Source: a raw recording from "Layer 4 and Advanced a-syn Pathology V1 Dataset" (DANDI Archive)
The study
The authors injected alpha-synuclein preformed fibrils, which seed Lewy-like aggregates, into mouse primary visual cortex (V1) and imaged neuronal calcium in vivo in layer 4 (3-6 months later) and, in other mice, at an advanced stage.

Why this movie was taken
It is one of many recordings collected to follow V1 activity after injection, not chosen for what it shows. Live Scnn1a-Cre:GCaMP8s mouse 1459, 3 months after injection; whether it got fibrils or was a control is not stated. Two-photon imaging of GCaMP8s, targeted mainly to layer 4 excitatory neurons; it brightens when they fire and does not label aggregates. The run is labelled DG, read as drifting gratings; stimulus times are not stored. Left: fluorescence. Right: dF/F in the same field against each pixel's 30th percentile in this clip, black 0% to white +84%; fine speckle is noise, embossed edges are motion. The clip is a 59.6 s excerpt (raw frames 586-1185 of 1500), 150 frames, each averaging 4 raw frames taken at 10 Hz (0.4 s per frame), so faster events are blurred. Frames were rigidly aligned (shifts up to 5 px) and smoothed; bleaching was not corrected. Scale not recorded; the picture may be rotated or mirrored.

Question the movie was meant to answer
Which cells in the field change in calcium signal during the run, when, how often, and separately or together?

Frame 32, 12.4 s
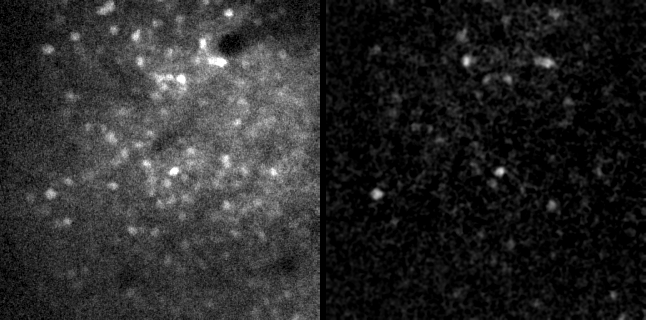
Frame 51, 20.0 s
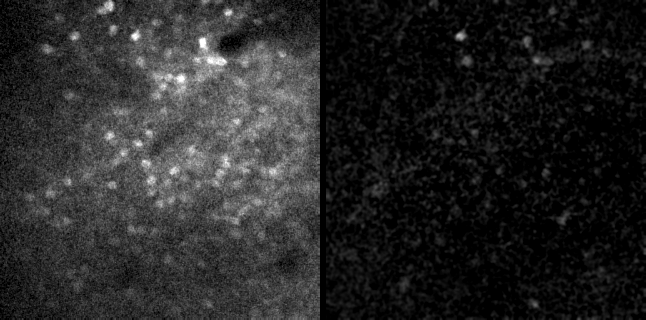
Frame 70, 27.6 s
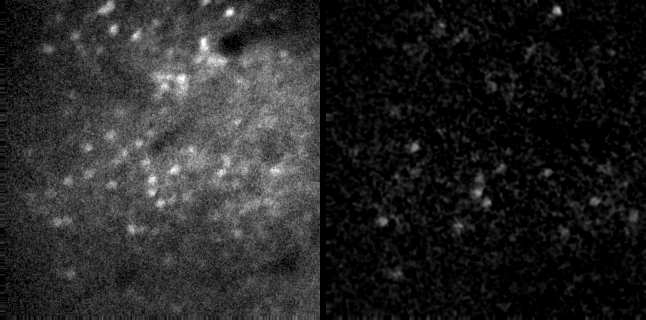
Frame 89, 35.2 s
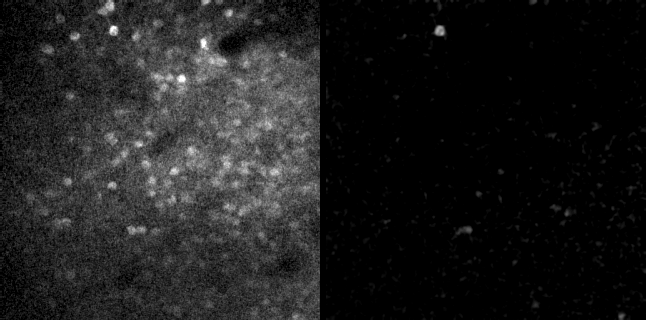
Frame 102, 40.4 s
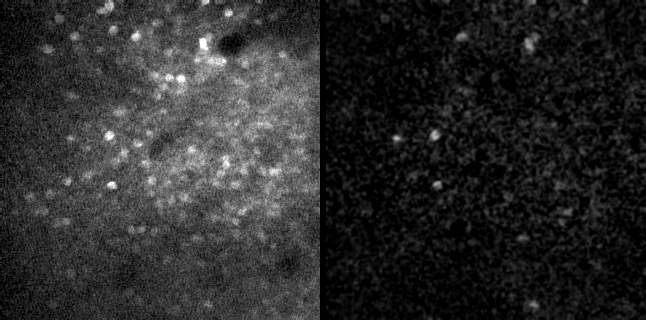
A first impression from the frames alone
A second recurring set: four cells raised at about 11-14 s are raised together again at 44-45 s. Seen: the lower-left neuron, the cell above the cluster and the vessel-abutting cell are all raised at 12.4 s, and the upper-left cell is raised at 11.6 s. All four are strong within about a second at 44.0-45.2 s, at matching positions. The notes recorded a repeat for two of them, but not the wider group. The central cell was strong in the first episode and absent in the second, so the repeat is partial. Inference: together with the return of the opening set near 50 s, this suggests that at least two groups alternate, as orientation-preferring groups or recurring network states could do. Brain movement at 44-45 s and selection after viewing weaken the case.

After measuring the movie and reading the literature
Three cells re-brighten, second time in field-wide burst
Three of the four named mouse visual-cortex cells brighten together twice in a minute, but the second time about half of all active cells do so too, and the overlap between the two moments is what chance would give, so two alternating groups are not shown.

The tests that would decide this cannot be run: grating times, behaviour, the other 900 raw frames and axial position are not available. The test that could be run, overlap between the two episodes, came out against a wider recurring group.

The first reader saw something real. Three of the four named cells, lower-left, above-cluster and vessel-abutting, brighten together at about 11-15 s and again around 44 s, well above noise and with soma-shaped signal. The fourth does not belong: the upper-left neuron was active from 6.4 s and falling as the others rose, rank 116 of 118 in change, and outside the second event it correlates with them at 0.20 or less.

The second episode is the busiest moment of the clip. Of 118 active cells, 31 are active in the first window and 64 in the second; 17 are in both, where 16.8 are expected. No choice of neuropil weight or threshold made the overlap significant (16 tried, lowest P=0.083). About 22 shared cells would have been needed, so a large repeat is disfavoured but a subset of three to five is not. Population patterns at the two times correlate only 0.10-0.17.

Some measurements go against coincidence. Cells chosen only from the first episode rise more at 44 s than random cells, even with the population mean removed (top five, p below 0.001). Against their own shifted traces the top five give p=0.034, then 0.07 with the mean removed. The triplet's correlation of 0.65 stays at 0.56 without the mean, though hundreds of other triplets match it. A small co-tuned set therefore remains possible, at about 30%. My earlier clip-wide search failed its planted control and is set aside.

Sub-pixel shifts and few dimming somata argue against movement as the main cause. Frame averaging blurs onset order, and the short excerpt favours coincidences; neither made the rises.

My explanation, inferred and about 65% likely, is ordinary layer 4 activity with a field-wide event recruiting many cells, three of them noticed earlier. Its cause is untested. Two alternating groups are not supported. Registration finds no shared field with this mouse's other two movies, so these cells cannot be followed.

No source paper was found. The nearest opened paper, PMC8376248, already reports V1 ensembles recurring under gratings, tested against shuffles; PMC7092962 makes wide layer 4 recruitment expected. Nothing new is established, and with injection unknown nothing bears on alpha-synuclein.

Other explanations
1. Small co-tuned set (orientation, direction or retinotopy) driven twice. For: LL, AC, VA mean r 0.65, 0.68 without the second event, 0.56 without the population mean; first-window top risers exceed random cells at 44 s; none of the four uncorrected shift tests after mean removal is below 0.05. Against: reversed order; only two strong joint episodes; 462 triplets are as correlated, 1262 of 266,916 after mean removal; onset overlap 5 of 8, 3.0 expected, p=0.13. About 30%.
2. Two alternating groups or states. For: opening-set and first-window top-5 averages correlate -0.60; the opening set partly returns near 50 s (9-10 cells, 4.0-5.2 expected, z 2.7-3.1). Against: negative correlation is expected for sets picked at different times; the claimed second set is at chance. About 4%.
3. Motion or focus artefact as main cause. For: slightly larger local shifts, field-wide brightening. Against: soma-shaped raw rises of 23-60% in the four cells, sub-pixel shifts, 3% of cells below -10%. Axial motion not excluded. About 1%.
4. Pathology-driven synchrony: not testable; injection status unknown.

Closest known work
Nearest: PMC8376248 (opened, passages): layer 2/3 mouse V1, spontaneous and grating-evoked activity, about 4.6 ensembles per session, tested against shuffles, some preserved for weeks. Same: coactive V1 groups recurring under gratings. Differs: layer 2/3, 5-min sessions, statistically detected; here layer 4, 60 s, three cells twice. Left as new: nothing established.
PMC7092962 (opened, passages): about 90% of cells at layer 4 depth respond to gratings, with broader tuning than superficially. Same: makes wide recruitment expected. Differs: stimuli known.
PMC8643497 (opened, passages): striatal fibril seeding raises pairwise correlation during whisking in somatosensory layer 2/3, no difference when stationary. Same: synchrony after fibrils. Differs: region, layer, seeding site, control group.
PMC5030095 (not opened, abstract): locomotion modulates layers 2/3 and 4 of V1 during visual stimulation. Same: possible source of a field-wide event. Differs: the abstract makes no claim of recurring sets.
PMC11015011 (not opened, abstract): visual ensembles with activated and inactivated members. Relevant to alternation; different preparation and test.

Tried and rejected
Search-wide window test: no pair of windows passes (p=0.36), but a planted control shows it blind: planted repeats of 4-20 cells are detected in only 2-7% of runs. I withdraw it as negative evidence; it counts neither way. The direct two-window overlap gives z up to 3.1 for the visible opening-set repeat and needs about 22 shared cells for P<0.05.
Excerpting and processing: averaging 4 frames (0.4 s) blurs onsets, so order within 0.4 s is not meaningful; the dF/F baseline is specific to this clip and clipped at 0 and 84%; display saturation affects VA and CEN amplitudes in the left panel. The rises are present in the fluorescence panel too, so dF/F processing did not create them. A 60 s excerpt of a 150 s run can make a coincidence look like a pattern, and a field-wide event can make any choice of cells look like a set. Single-plane imaging cannot exclude out-of-focus light.
Motion as main cause: rejected. Eigenvalues: 2 exceed the shift null (24.1, 19.6 against 16.7), so cells covary, but this does not show recurrence. Periodicity: weak maxima at 36.0 and 39.6 s (about 0.2), not usable. Part of a check stopped on an indexing error; remaining measures were redone in a check. Not done: raw-rate and non-rigid analysis.

